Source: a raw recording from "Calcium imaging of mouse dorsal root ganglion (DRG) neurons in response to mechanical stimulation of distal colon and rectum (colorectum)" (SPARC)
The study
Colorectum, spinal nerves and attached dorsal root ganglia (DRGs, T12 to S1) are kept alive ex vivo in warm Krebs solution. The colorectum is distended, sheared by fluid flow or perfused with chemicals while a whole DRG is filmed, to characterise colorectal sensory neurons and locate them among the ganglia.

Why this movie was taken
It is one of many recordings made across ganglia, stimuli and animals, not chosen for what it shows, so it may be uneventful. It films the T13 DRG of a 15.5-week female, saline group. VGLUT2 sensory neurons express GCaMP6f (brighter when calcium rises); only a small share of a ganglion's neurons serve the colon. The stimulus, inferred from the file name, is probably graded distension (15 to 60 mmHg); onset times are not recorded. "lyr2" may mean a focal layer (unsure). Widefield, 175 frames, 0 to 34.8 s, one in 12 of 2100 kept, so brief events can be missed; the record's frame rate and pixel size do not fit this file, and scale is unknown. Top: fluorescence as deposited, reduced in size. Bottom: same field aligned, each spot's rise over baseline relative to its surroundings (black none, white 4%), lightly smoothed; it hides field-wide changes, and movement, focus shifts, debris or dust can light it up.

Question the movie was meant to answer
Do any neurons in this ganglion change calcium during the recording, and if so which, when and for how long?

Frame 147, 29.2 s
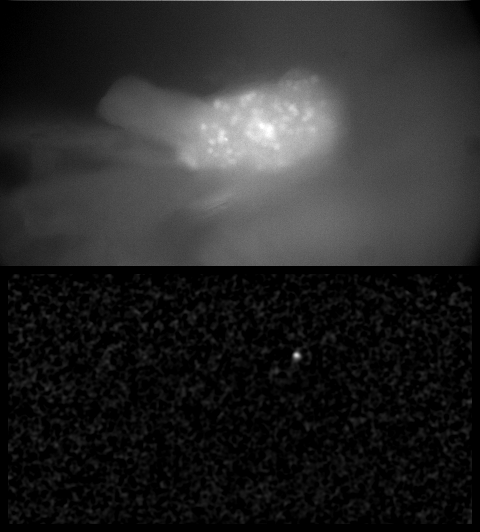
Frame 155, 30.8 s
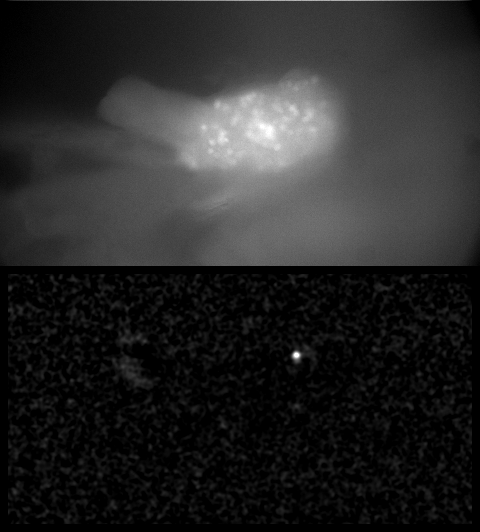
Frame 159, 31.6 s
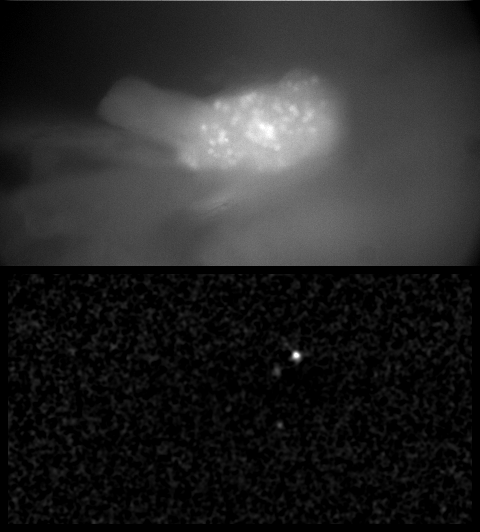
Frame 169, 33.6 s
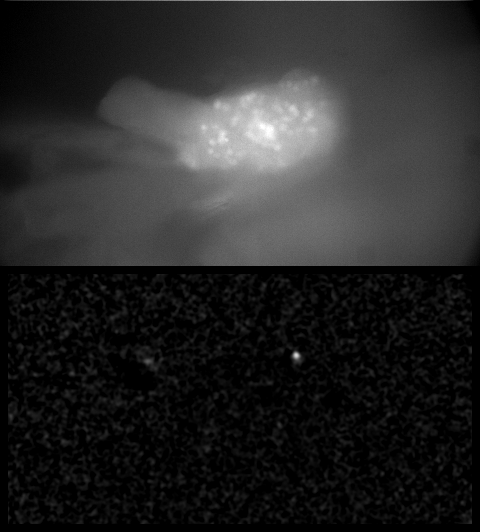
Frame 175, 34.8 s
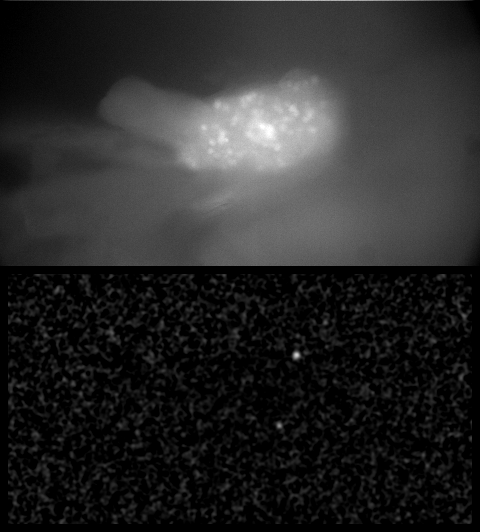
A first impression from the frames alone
One neuron holds calcium raised for over 7 s, built in stages and outlasting the probable end of the highest pressure step. Seen: the signal emerges at 27.2 s, holds a plateau at 28.0-28.8 s, climbs steeply from 29.0 s to 30.4 s (about 6% above its surroundings), falls by about a third, then levels off and recovers slightly to the end. Tissue springs back at 29.4-30.4 s without dimming it. Known: GCaMP6f in DRG somata usually recovers within 1-2 s after a spike [PMC6513768]. Inference: repeated firing that continues after release (after-discharge), a regenerative bout unrelated to the gut, or slow release from internal stores. It is the largest and least artefact-prone event here.

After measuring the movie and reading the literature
One gut-ganglion neuron switches on and stays bright
In one film of a mouse ganglion, 1 of 55 measured nerve cells brightened near the end of the strongest probable colon inflation and stayed bright after release, and it was brighter still, and steady, in two other films that were probably taken later.

What could not be tested comes first: recording order is inferred, and viability, nerve dependence and cause are unknown. The finding is one cell in one ganglion.

The first reader saw a neuron near the upper margin of a T13 ganglion hold raised calcium for the last 7 s of a film. That is confirmed. The soma leaves baseline at about 27.5 s, pauses near +2%, climbs from 29.0 s to about +7% at 30.4 s, loses about a third, and ends near +4.5%. Of 55 soma-like peaks it is the only one raised at the end. Earlier frames with matching position and sharpness show nothing, and the spot moves with the tissue, so movement, focus and fixed dust are unlikely. The event is in the unprocessed panel; one frame in 12 cannot create it but hides single spikes.

Tissue jumps give the stimulus clock: four steps of about 5 s, the last from 24.4 to 29.5 s, fitting the published 15-60 mmHg protocol. The rise begins about 3 s into the probable 60 mmHg step and outlasts it by at least 5 s. This alone would suggest an after-discharge.

The other films change the picture. In lyr2_3 and lyr3_2 the same soma, again 1 of 55, is about 9-10% above its lyr2_2 baseline throughout, with no more fluctuation than other cells and no response to lyr3_2's distension. In lyr1_2 and lyr1_3 it is off, and would have been visible if on. Numbering, brightness and geometry favour the order lyr2_2, lyr2_3, lyr3_2, so the event probably starts a lasting high-calcium state.

Two measurements go against the simplest form. Calcium fell before the film ended, so it must have risen again between films. And image similarity places lyr1 after lyr3, contrary to its number; if so, the cell later returned to rest and was probably not dying. Cell failure therefore leads at only 40%, with continuous fast firing the main rival, since GCaMP6f fuses above about 4-8 Hz. A short after-discharge plus a separate later episode also remains. Whether pressure triggered it cannot be told from one onset in three distension films.

The source paper describes evoked transients and classes; the passages read show no such state. The nearest known result is the persistent rise that NGF causes in ganglion explants. This is a new case of a known kind, and a caution: a cell changing state can look like a high-threshold distension response.

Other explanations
1. Continuous fast firing that began in the top step and lasted through the later films (22%). For: GCaMP6f summates above 0.5 Hz and fuses above about 4-8 Hz, so it could look flat; it would be reversible if lyr1 came last. Against: no excess fluctuation over other cells; the source group cites about 5 Hz as the maximum for colorectal afferents.

2. High-threshold afferent with a short after-discharge, the later brightness being a separate episode (16%). For: onset in the probable 60 mmHg step, climb before release, partial fall after. Against: no response in lyr1_2, also after re-registering its unstable frames (2-s means 0.1-0.4%, 25-35 s), nor in lyr3_2, where a raised baseline could hide one.

3. Regenerative or store-driven bout unrelated to the gut, with separate later brightness (10%). For: another cell (b) ramps slowly over 10 s or more in both shear films opened. Against: does not by itself explain the lasting high state.

4. lyr2_3 and lyr3_2 recorded before lyr2_2: the bright cell faded, then climbed again (7%). Against: numbering, brightness and geometry asymmetries.

5. Movement, focus, dust or debris (3%). Against: matched frames, movement with tissue, graded rise and fall. A fluorescent particle lodged on tissue is not formally excluded.

6. Non-neuronal source (2%). Against: VGLUT2-driven expression.

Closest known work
Nearest: PMC7961361 (opened, keyword passages). Intact DRG explants, GCaMP3: NGF causes a slow-onset, persistent calcium rise in a subset of neurons. Same: slow, persistent, intact explant. Differs: chemical cause, many cells, minutes-long exposure. Left as new: one cell, onset filmed within a probable distension step, with the same soma raised in two other films; the cause is untested.

PMC7991386 (opened): same rig, preparation and stimulus; evoked transients and classes; nothing found on a raised state that outlasts the step.

PMC6513768 (opened): same group and indicator, lumbosacral ganglia; GCaMP6f usually returns to baseline in 1-2 s and summates with firing, confirming the first reader's citation.

PMC6709205 (opened, keyword passages): ex vivo DRG, GCaMP6s; trains above 50 spikes give a plateau in the decay or a slope change in the rise, similar to the staged waveform; no state lasting into later recordings in those passages.

PMC11017743 (opened, keyword passages): in vivo GCaMP6s; lidocaine reveals the true baseline of spontaneously active neurons, so firing can hold apparent baseline up. Inflamed mice, nerve block tested.

PMC6971316 (opened, keyword passages): mouse lumbar splanchnic multiunit firing returns to baseline after colon distension ends.

PMC4118315 (search abstract only): store-operated calcium entry in DRG nociceptors, a possible mechanism.

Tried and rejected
- Focus or position as cause: rejected by matched frames.
- Fixed dust: rejected, the spot moves with the tissue.
- Out-of-focus masking in lyr1: rejected by the blur control.
- Registration failure hiding a response in lyr1_2: frames re-registered, still none.
- Display scaling between movies: handled by a linear fit over the ganglion; of 54 other peaks, none exceeds +1.2% in lyr2_3 or lyr3_2 at start or end. One other peak falls to -6.0% in lyr3_2, so lasting change downward also occurs, or focus does this.
- Repeatable distension response: not found in 2 of 2 films; the same measurement finds 2-5% transients in cells c, f and g.
- Recording order: tested by brightness and geometry; supports lyr2_2, lyr2_3, lyr3_2 but not lyr1 first.
- Literature: ten searches, none found this waveform carried across recordings.
- Not run: lyr3_3 (movie limit), full frame rate, timestamps.

